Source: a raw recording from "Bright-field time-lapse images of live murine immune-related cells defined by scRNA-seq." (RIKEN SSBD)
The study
The depositors filmed single live mouse cells in bright field, then isolated each with an automated cell picker and profiled it by single-cell RNA sequencing, which gave its type. One set covers three cell lines (T cell, leukemia, hematopoietic progenitor); another covers primary CD4+ T, CD8+ T and B cells from blood.

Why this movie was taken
It is one recording of many, in a collection linking the label-free appearance of live cells to a sequencing-defined type. This cell was assigned to the T cell line; the three lines were apparently imaged as a mixture (inferred from the file name). Greyscale transmitted light, Nikon Ti2-E, 20x objective, one focal plane; brightness is optical contrast and depends on focus, with no reporter. 30 frames, 1 min apart, 0 to 29 min. The field is a 32 x 32 µm crop, enlarged 4x (0.08 µm per pixel as shown; original 0.32 µm), so fine detail is limited. The crop appears re-centred on the cell in each frame, so travel across the dish cannot be read. No treatment or control is recorded; medium, temperature and substrate are unknown.

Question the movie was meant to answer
What do the outline, size and internal texture of a single T-line cell look like over 29 min, and do they change?

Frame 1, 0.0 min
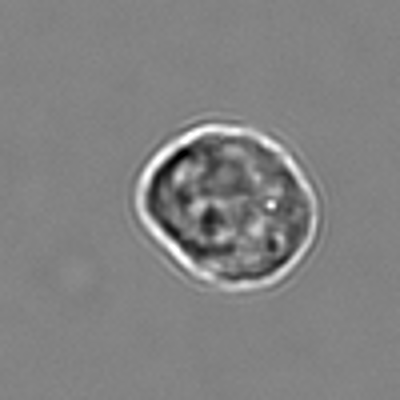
This is a single mouse T-lineage cell from a proliferating line, about 13-14 µm across, which is roughly twice the diameter usual for a resting mouse T cell and fits a growing lymphoblast. In such cells a large nucleus with prominent nucleoli fills most of the volume, leaving a thin cytoplasm of mitochondria, vesicles and sometimes lipid droplets. Beneath the membrane, an actomyosin cortex sets the outline: even tension keeps the cell round, while local actin assembly or cortical weakening produces ruffles, a leading edge or blebs. With no label or recorded stimulus, the movie asks how far this outline, size and texture vary spontaneously over half an hour in a cell later typed by its transcripts.

At the start the cell is compact and probably intact, enclosed by a continuous, smooth edge with no bleb, tail or cleavage furrow. Its cortex is not perfectly relaxed into a sphere: the outline is slightly angular, with flatter stretches along some sides, suggesting uneven tension or weak contact with the substrate. The interior is heterogeneous. The dark patches could be nucleoli or dense organelles, and the small, very bright spot off-centre is probably a refractile droplet or vesicle; a single focal plane cannot settle these identities or trace the nuclear boundary.

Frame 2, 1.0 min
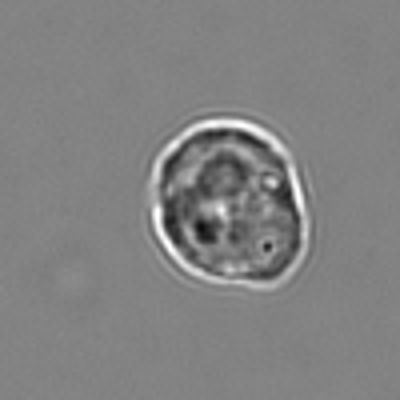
The cell is actively reshaping rather than holding a fixed outline. In one minute it narrows from about 14 to 12.5 µm along its original long axis, but it does not become rounder: the long axis stays near 14 µm and swings by about 50°, toward a new blunt corner that forms near the small dark granule, beside a shallow dent. Actomyosin probably tightens the cortex along the flanks while cytoplasm pushes out where it is weaker. The corner is too small and smooth to call a bleb or a leading edge. Projected area falls by only about 5%, which need not mean lost volume, since the cell may have become taller or tilted.

The contents move much less than the outline. The bright droplet-like body now lies nearer the rim and looks broader, and the dark granule has become a sharper point, so both may have shifted in depth. A rounded domain about 4 µm across, faint before, stands out more clearly in almost the same place, possibly a large nucleolus or part of the nucleus. Because this domain and the dark granule barely move while the long axis swings, true deformation explains the change better than rolling of the whole cell.

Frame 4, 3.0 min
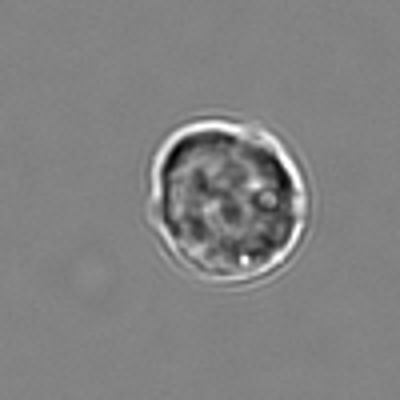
The cell draws in its blunt corner and becomes rounder, while small surface irregularities appear elsewhere. Its long dimension shortens from about 14 to 13 µm with little change in width, so cortical tension has probably evened out the large-scale shape. The surface itself stays restless. At 2 min the side that carried the corner has a faint, speckled margin, perhaps a ruffled or tilted surface. By 3 min that margin is distinct again, and small bumps or folds interrupt the edge at separate sites. These could be short actin-driven ruffles or tiny blebs, but none has grown into a leading edge.

Inside, a round body roughly 1.5-2 µm wide stays near the same flank and now looks ring-like, fitting a vesicle or droplet. The 4 µm domain is no longer distinct, weakening its reading as a large nucleolus. A bright point near the margin could be the former dark granule at another depth. Rolling or refocusing could explain much of this internal change.

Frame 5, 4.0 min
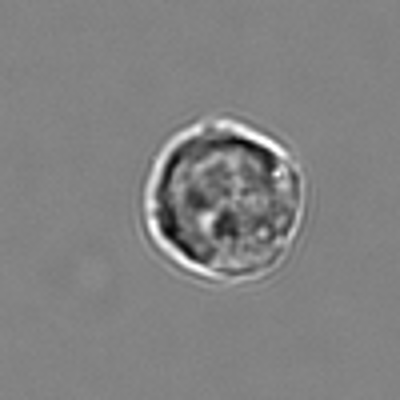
The cell becomes more asymmetric without becoming much larger: it is still about 12.5-13 µm across, but one flank now looks different from the rest. There, over roughly a third of the perimeter, the thick bright edge gives way at a shoulder to a thin, gently bowed margin over pale, granular cytoplasm. The cortex may have relaxed locally and let organelle-containing cytoplasm spread into a broad, low bulge, while the opposite side stays firmly bounded. Tilt of that flank out of focus could look similar, and nothing yet shows directed migration.

The cell may also have turned. Two refractile bodies lie near the thin flank, about 5 µm apart, the same spacing as the ring-like body and the bright granule of the last minute. If they are the same pair, both have swung about the centre by roughly 30°. The bump on the upper flank and the break beside the ring-like body could have been carried by a similar angle to become the present notch and shoulder. This fits in-plane turning, so the small edge irregularities may have moved rather than vanished. The match is not exact: the two bodies change their distance from the centre and a mark on the far side stays put, so rolling in depth, transport or mistaken identity remains possible.

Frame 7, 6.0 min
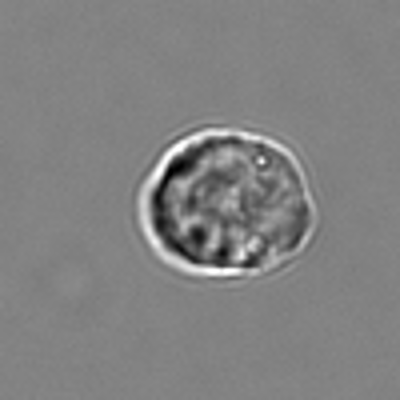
The cell is polarising: it lengthens toward the thin-edged flank and narrows across it. That axis grows from about 12.7 to 14 µm while the perpendicular one falls from about 13 to 12 µm, with most of the narrowing in the second minute. Projected area hardly changes, which fits redistribution of cytoplasm rather than swelling. Probably the actomyosin cortex squeezes the thick-edged sides and opposite end, and the weaker flank yields.

That flank ends as a blunt, finely granular lobe, set off by a shallow dent on one side and a shoulder on the other. Two refractile granules, probably droplets or vesicles, sit at its base. If they are the same ones seen at 4 min, the margin has moved from roughly 2.5 to 4.5 µm ahead of them, which favours real bulging over the tilt considered earlier. The lobe is broader than a typical bleb and grows over two minutes, whereas T-cell blebs in other work expanded in about 20 s and retracted in about 30 s (PMC7028084); actin-driven protrusion remains possible. Because the crop follows the cell, this shows polarity but not migration.

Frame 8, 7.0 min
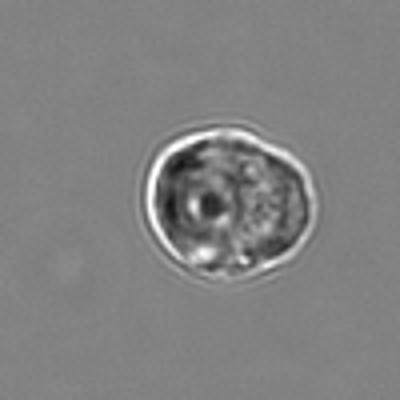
The cell keeps its polarity but stops lengthening: its long axis holds near 13.5-14 µm while it widens by roughly half a micrometre across it. The lobe gains a smoother, more continuous edge as the notch at its lower base fills, and a shallow dent forms on the opposite flank. Cortical tension has probably shifted around the lobe's base, perhaps with cortex rebuilding over it, though a change of tilt could also strengthen that edge.

Inside, the cell now separates into a finely granular zone toward the lobe, probably organelle-rich cytoplasm, and a rounded domain about 5-6 µm across, possibly part of the nucleus. The roughly 2 µm dark body within it could be a nucleolus or a vacuole. If it is the similar body seen near the margin at 6 min, it moved about 2.5 µm inward, so rolling probably contributes. The granular lobe could be either end of the cell: in migrating T cells the centrosome and most microtubules lie behind the nucleus in the trailing uropod (PMC4386920), so organelle-rich cytoplasm does not by itself mark a front.

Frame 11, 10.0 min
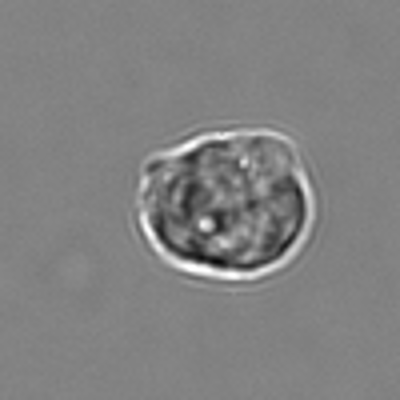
The cell loses its single front-to-back axis and yields at two separate places. By 8 min the lobe has drawn back and the long axis has dropped from about 13.5 to 12.5 µm, with a blunt peak on an adjacent side. At 9 min it is a smooth oval of about 13 by 11 µm. By 10 min the axis is back near 14 µm, but the shape is new: a broad, pale granular lobe with a thin edge near the old lobe, and a blunt corner with a thin, speckled margin at the opposite end, joined by a shallowly concave, thick-edged side. Probably the cortex contracts along that side while cytoplasm bulges, or actin assembles, at both shoulders. So the earlier polarity was transient, and neither end can be called front or rear.

The dark body stays near the cell's middle through 9 min, shifting about 0.8 µm each minute. Because it lies close to the centre, in-plane turning would hardly move it, so its steadiness does not exclude rotation. A granule near the flank at 8 min may be the ring-like one near the top at 9 min; if so, the contents swung by roughly 65°, though a second particle would look the same. At 10 min a bright, droplet-like body lies beside a dark patch near the middle; a neighbour or a change of depth could explain it.

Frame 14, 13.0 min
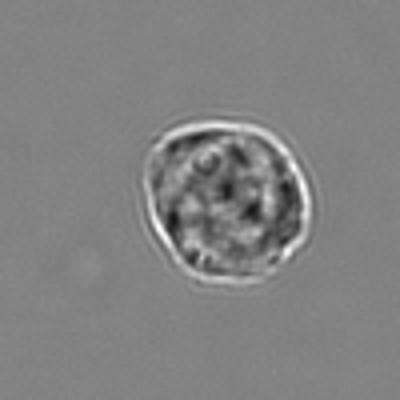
The cell pulls both soft shoulders back and rounds up, then softens again at another part of its edge. The granular lobe is gone by 11 min, but a faint, smooth cap about 4 µm wide still stands over the site of the opposite corner, outside a dark inner edge, and the cell remains about 14 by 12 µm. Cytoplasm has probably pushed past a weakened cortex there, as in a shallow bleb. By 12 min the cap has gone and a thick, slightly angular edge surrounds the whole cell, which measures about 13.4 by 12.8 µm, so contractile cortex has probably rebuilt over both bulges, with little sign of a change in size. At 13 min a flank that had been thick-edged bows out as a thin, granular margin ending at a notch, and a second flank thins too.

Some contents shift together, but whole-cell turning is not established. The bright granule and the central dark patch stay roughly 5 µm apart while the line joining them swings by about 55° by 12 min, before the patch gives way to two smaller ones. Yet the droplet-like body beside the patch hardly moves, so their separation grows from about 1 to 2.5 µm, and the 11 min cap sits where the old corner was. Independent transport, or depth changes that alter which bodies are in focus, would fit as well.

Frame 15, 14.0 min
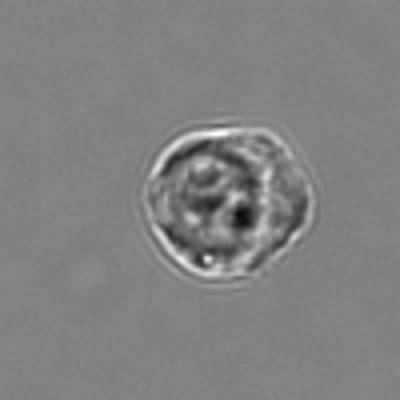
The cell shifts its soft side again: the granular bulge of the last minute flattens into a straight oblique flank, while the neighbouring thick-edged side turns into a blunt, thin-rimmed corner. Its width stays near 13 µm while the perpendicular dimension drops from about 12.8 to 12 µm, so contractile cortex probably tightens over one site as it loosens beside it. The dark central body, if the same, shifts only about 1 µm, which favours real cortical change here, though it lies too near the centre to exclude turning and tilt could still thin the edge. The ring-like granule near the upper rim is no longer distinct, and a sharp bright one appears near the lower rim where there were only faint specks, so focus or depth has changed too.

A rounded domain roughly 8-9 µm across now stands apart from a crescent of paler, granular material beneath the yielding flank, with a bright seam between them. This is probably the nucleus lying off-centre, its dark bodies perhaps nucleoli, with cytoplasm gathered to one side. It is a better nuclear candidate than the 5-6 µm domain at 7 min, but a surface fold could also make the seam.

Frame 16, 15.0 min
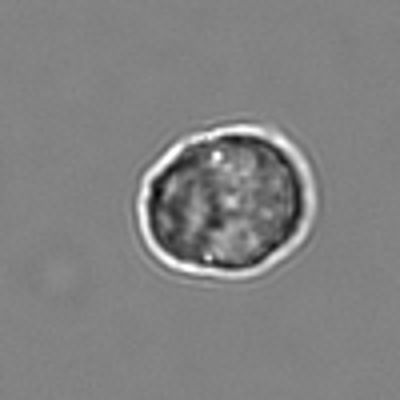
The cell loses its blunt soft corner and becomes a broad oval with a continuous rim, so that bulge lasted only a minute or two. The yielding flank is now evenly curved, while a shallow dent and an angular shoulder mark the opposite upper side, so the cortex is probably still unevenly tensioned. The oval measures about 14 by 12.4 µm, but its rim has thickened around the whole perimeter, which suggests a change in cell height or focus and makes the slight enlargement doubtful. Earlier notes therefore leaned too heavily on rim thickness as a sign of cortical strength; bulges and dents are safer evidence.

The bright seam and the rounded 8-9 µm domain are gone, so the nuclear reading is now less secure. Finely granular material fills much of the cell beside a darker zone. The granule near the lower rim hardly moves, while a second appears near the upper rim, probably from another depth. This argues against simple in-plane rotation, though tilting remains possible.

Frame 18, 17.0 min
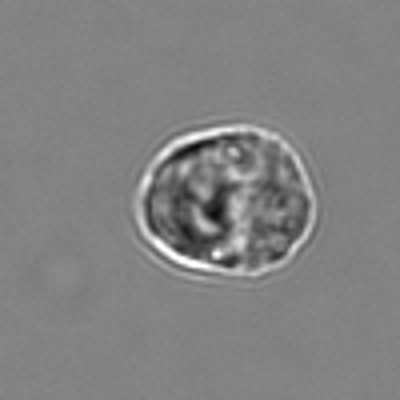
The cell briefly pinches off a broad lobe, then smooths it into a soft, granular end. At 16 min, shallow dents on two roughly opposite flanks set off one end, and a blunt peak rises beside one dent. By 17 min the dents have largely filled, leaving an egg-shaped cell with a small shoulder. Probably contractile cortex tightened around the lobe's base and then relaxed. A pinch that fades within a minute argues against cytokinesis. The cell stays about 14-14.5 by 12-12.5 µm, so cytoplasm is probably redistributed without swelling.

Two bright granules near opposite flanks, if the same bodies throughout, shift only about 1-1.5 µm, making large rotation unlikely and favouring real deformation. A bright band now separates the granular end from a smoother domain containing dark patches. Its return strengthens the 14 min reading of an off-centre nucleus with organelle-rich cytoplasm to one side, though the nuclear edge is still not traceable. The upper granule turns ring-like, perhaps by changing depth.

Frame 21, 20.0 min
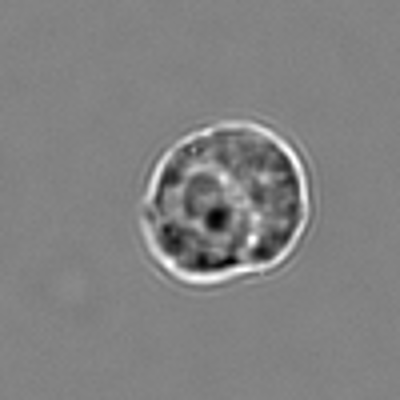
The cell holds its elongated shape until 19 min, then rounds up within a minute as its contents appear to turn. It stays about 14-14.7 by 11.7 µm while shallow dents at 18 min again set off the thin-edged, granular end. By 20 min it is about 13 by 12.7 µm, so the cortex has probably drawn that lobe in. Its outline is still uneven, with a notch on one side and a deep dent below.

The internal motion is not one steady turn. Up to 19 min the 2 µm dark body drifts about 2 µm toward the upper flank while the nearby bright granule moves only about 1 µm, so rolling in depth or independent movement is likely. In the last minute the dark body comes back about 2.7 µm. Two bright granules like those at 17 min then lie about 8.5 µm apart, much as before, but the line joining them has swung by roughly 40°, and the boundary seam has swung by a similar angle in the same sense. The side notch barely moves, so the interior may have turned beneath the surface, unless the notch re-formed.

The curved seam again bounds a rounded domain, about 7-8 µm across, from granular cytoplasm. This third appearance supports an off-centre nucleus. The recurring compact dark body inside is probably a nucleolus, though a vacuole remains possible.

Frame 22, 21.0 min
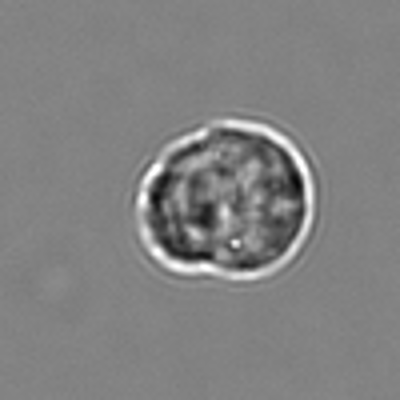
The cell elongates again while it and its contents appear to turn together, now back in the opposite sense to the last minute. Its long dimension grows from about 13 to 14 µm while the perpendicular one stays near 13 µm, and a shallow dent below and an angular break above now set off a broad, blunt end. Cortical tension has probably become uneven again, though the thicker rim suggests a height or focus change that could exaggerate the enlargement.

The line joining the two bright granules, if they are the same bodies, swings back by roughly 20-25°, and the dark body and the lower dent shift around the perimeter by a similar angle in the same direction. The side notch has gone from its old place, and a small break now lies about 25° further round. Surface and interior therefore probably rotated together here, which weakens the earlier idea of contents turning beneath a fixed surface. The reversal argues against a steady spin and fits a loosely attached cell rocking as its shape changes. A small step at the top stays put, so some local reshaping remains likely.

The seam fades and the dark body blurs, probably through tilt or depth, leaving the nuclear border untraceable.

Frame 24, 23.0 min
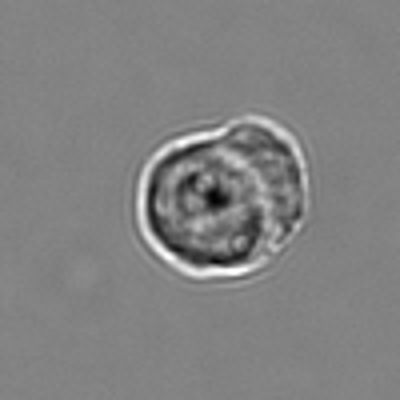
The cell sets off another soft, granular lobe, this time with little turning. At 22 min the lower dent has filled, the upper flank is broadly concave, and the margin breaks at the lower far corner. By 23 min the concavity has sharpened into a step and the lobe's edge has thinned, ending in a speckled, flattened stretch. The cell goes from about 14 to 14.4 and then 13.5 µm long with little change in width, so it is probably redistributing cytoplasm around a local cortical constriction rather than swelling.

The lower granule stays within about 1 µm and the dark body shifts only 1-1.5 µm, so the rotation seen earlier has nearly stopped. The granule blurs into a ring, probably by changing depth.

The curved seam returns, bounding a rounded domain 9-10 µm across. Because it now runs from the step to the marginal break, it may mark the lobe's base or a surface fold, so the earlier notes were too ready to take it as the nuclear border. An off-centre nucleus beside it remains plausible.

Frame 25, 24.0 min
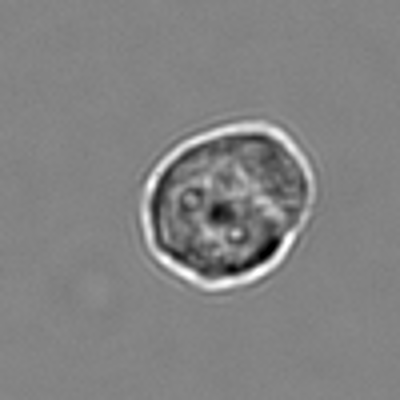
The cell merges its lobe back into a single smoother outline without yet rounding up. The upper step and the concavity beside it fill almost completely within a minute, while the flattened, speckled stretch below gives way to one small, sharp step. That step lies about 25° further round the perimeter, toward the lobe, although the blunt lower corner and the dark body hardly move. The cell has probably not turned much; instead, tension at the upper constriction has relaxed and the firmer margin has advanced over part of the lobe's base. At about 14 by 12 µm it is still elongated toward the old lobe and hardly changed in size, so the lobe has been smoothed in rather than withdrawn, and neither swelling nor rounding is shown.

The seam breaks up as the upper step disappears, leaving a short remnant near the surviving lower step. This supports a surface fold at the lobe's base over the nuclear border. The lower granule, if the same, shifts about 1.5 µm inward and a second ring-like body appears across the dark body, so tilt or local transport probably contributes.

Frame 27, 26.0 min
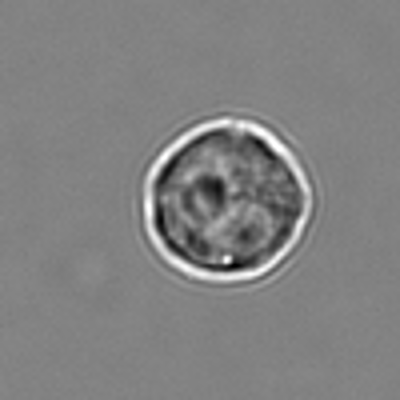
The cell finishes taking in its lobe and rounds up, but breaks in its edge still come and go. It shortens from about 14 to 13 µm along the old lobe axis and widens slightly across it, mostly by 25 min, with little change in projected area, so cytoplasm is probably redistributed as cortical tension evens out. At 25 min the step on the lobe's side persists as a small corner, while a new gap with a faint, speckled fringe opens on the opposite lower flank. By 26 min the gap has closed, the step has softened to a blunt point, and a small break marks the top. The fringe could be a short ruffle or tiny bleb, since resealed.

The two ring-like bodies, if the same, separate from about 4.5 to 5.7 µm by 25 min, so rigid in-plane turning cannot explain their motion. By 26 min neither is clearly traceable: a sharp bright granule lies near the lower rim, and the dark body has become part of a broader arc. Tilt, depth change or organelle transport is likely. With the seam gone, the nuclear border remains unresolved.

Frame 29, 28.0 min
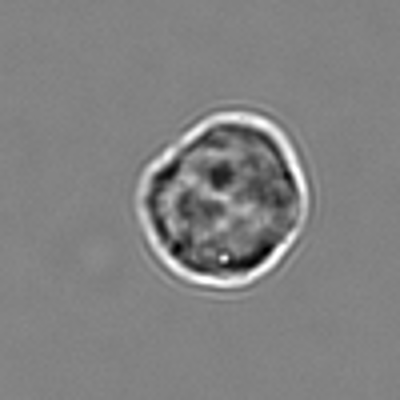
The cell pushes out a new bulge where its upper edge had broken, then absorbs it into a broader end. By 27 min a smooth cap about 4 µm wide, thin-edged and paler than the cytoplasm below, stands over the 26 min gap. This is the most bleb-like protrusion so far: the cortex probably failed locally and pressure drove cytoplasm out. That break was therefore probably a precursor, not just a passing irregularity. By 28 min the end is wide and thick-rimmed, which could mean a rebuilt cortex, though focus can also thicken the rim. The shoulder beside it has sharpened into a dent, while the opposite lower flank thins.

The cell grows from about 13.3 to 14 µm along this axis, with little change in width. The lower bright granule and the dark body each stay within about 1 µm, so rolling is unlikely to explain the bulge. The dark body is again a compact patch about 2 µm wide, beside a second, fainter one. Its persistence fits a nucleolus, but does not exclude a vacuole.

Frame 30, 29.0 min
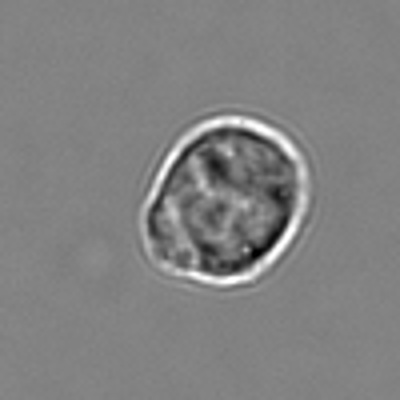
The cell ends the recording by setting off another soft, granular lobe, now at its lower flank, while the dent above last minute's broad end smooths out. The lobe has a thin, pale margin between a shoulder and a shallow lower dent. The cell hardly lengthens, but its long axis, still about 14 µm, swings toward the lobe and the cell narrows across it by about 1 µm. Uneven cortical tension is probably squeezing the flanks and pushing organelle-rich cytoplasm into a weaker sector. The bright granule and the thin-edged far side shift around the perimeter by roughly 20°, so the cell probably also turned and may have carried the old shoulder to the lobe's edge. The lower dent and the pale granular margin are new, so turning alone is not enough.

The curved seam returns across the lobe's base, from shoulder to dent, again favouring a constriction or surface fold over the nuclear border.

Over 29 min this T-line cell stays roughly 11-15 µm across, with transient bulges but no division, lasting polarity or visible breakdown.

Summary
This T-line cell behaves as a soft, pressurised body inside a restless actomyosin cortex. Uneven tension probably squeezes cytoplasm into weaker sectors, and recovering tension draws it back. The cell starts compact and slightly angular (0 min), then polarises into a granular lobe (4-7 min) that retracts by 8 min. Two opposite soft ends follow at 10 min; one is left as a faint cap at 11 min, and the cell rounds up by 12 min. Further bulges form and flatten at 13-14 min. One end is pinched at 16 min, and the cell stays elongated until it rounds at 20 min. A lobe with a sharp step appears at 23 min, merges into the outline at 24 min and is taken in as the cell rounds by 25-26 min. A bleb-like cap rises at 27 min, and a last lobe forms at 29 min. Granules and dark bodies shift throughout, with apparent turning one way by about 40° by 20 min and back by 20-25° at 21 min. The cell neither divides, holds a lasting polarity nor visibly breaks down. Cortical tension itself was not measured. The re-centred crop hides travel, but a faint out-of-focus speck stays 11-15 µm away; if that speck is fixed, the cell ended only about 2 µm from where it began relative to it.

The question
The movie answers the question partly. Outline clearly changes: it is angular at 0 min, lobed at 6, oval at 15, and constricted around a lobe at 23 and 29 min. Size changes little: dimensions stay roughly 11-15 µm and projected area stays within about 10% of its mean, with no sustained swelling or shrinkage, although one focal plane cannot give volume. Texture is heterogeneous and changes each minute, with bright granules, compact dark patches and granular cytoplasm, but tilt and focus contribute and neither organelles nor the nuclear border can be identified. Minute intervals miss faster events: blebs in T cells elsewhere expanded in about 20 s and retracted in about 30 s (PMC7028084). Nor is this cell a template for its line. One other T-line cell in the collection repeatedly throws out larger, clear blebs, and another stays rounded with an obvious nucleus, so the outline alone does not define the type.

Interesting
1. Lobes repeatedly form and are reabsorbed within about one to four minutes, at different sites. This could reflect cycles of local cortical weakening and repair. Most are broad and granular, unlike the smooth, clear blebs of the other T-line cell, so they may not be simple blebs. I am confident of the shape changes but only moderately of the mechanism. Imaging actin and myosin reporters every few seconds, with and without a myosin inhibitor, would separate blebs from actin-driven protrusions.

2. A bright seam comes and goes (14, 17, 20, 23 and 29 min). It crosses the lobe base at 23 and 29 min, and it broke up when the upper step disappeared at 24 min. It could be a surface fold or constriction ring, or the edge of an off-centre nucleus. In the T-line cell with an obvious nucleus, the round border persists from frame to frame, which this seam does not. I favour the fold, with low to moderate confidence. Membrane and DNA dyes in three-dimensional stacks would decide.

3. The cell or its contents seem to rock rather than spin. The clearest case is the turn by 20 min that reverses at 21 min, when granules, dark body and edge dent all swing back together. Earlier swings, near 3-4 and 10-12 min, are less certain because particle identity is doubtful and neighbouring bodies did not always follow. Confidence is moderate for the reversal and low for the rest. Tracking labelled nucleus, organelles and surface beads, with and without flow or adhesion, would test this.

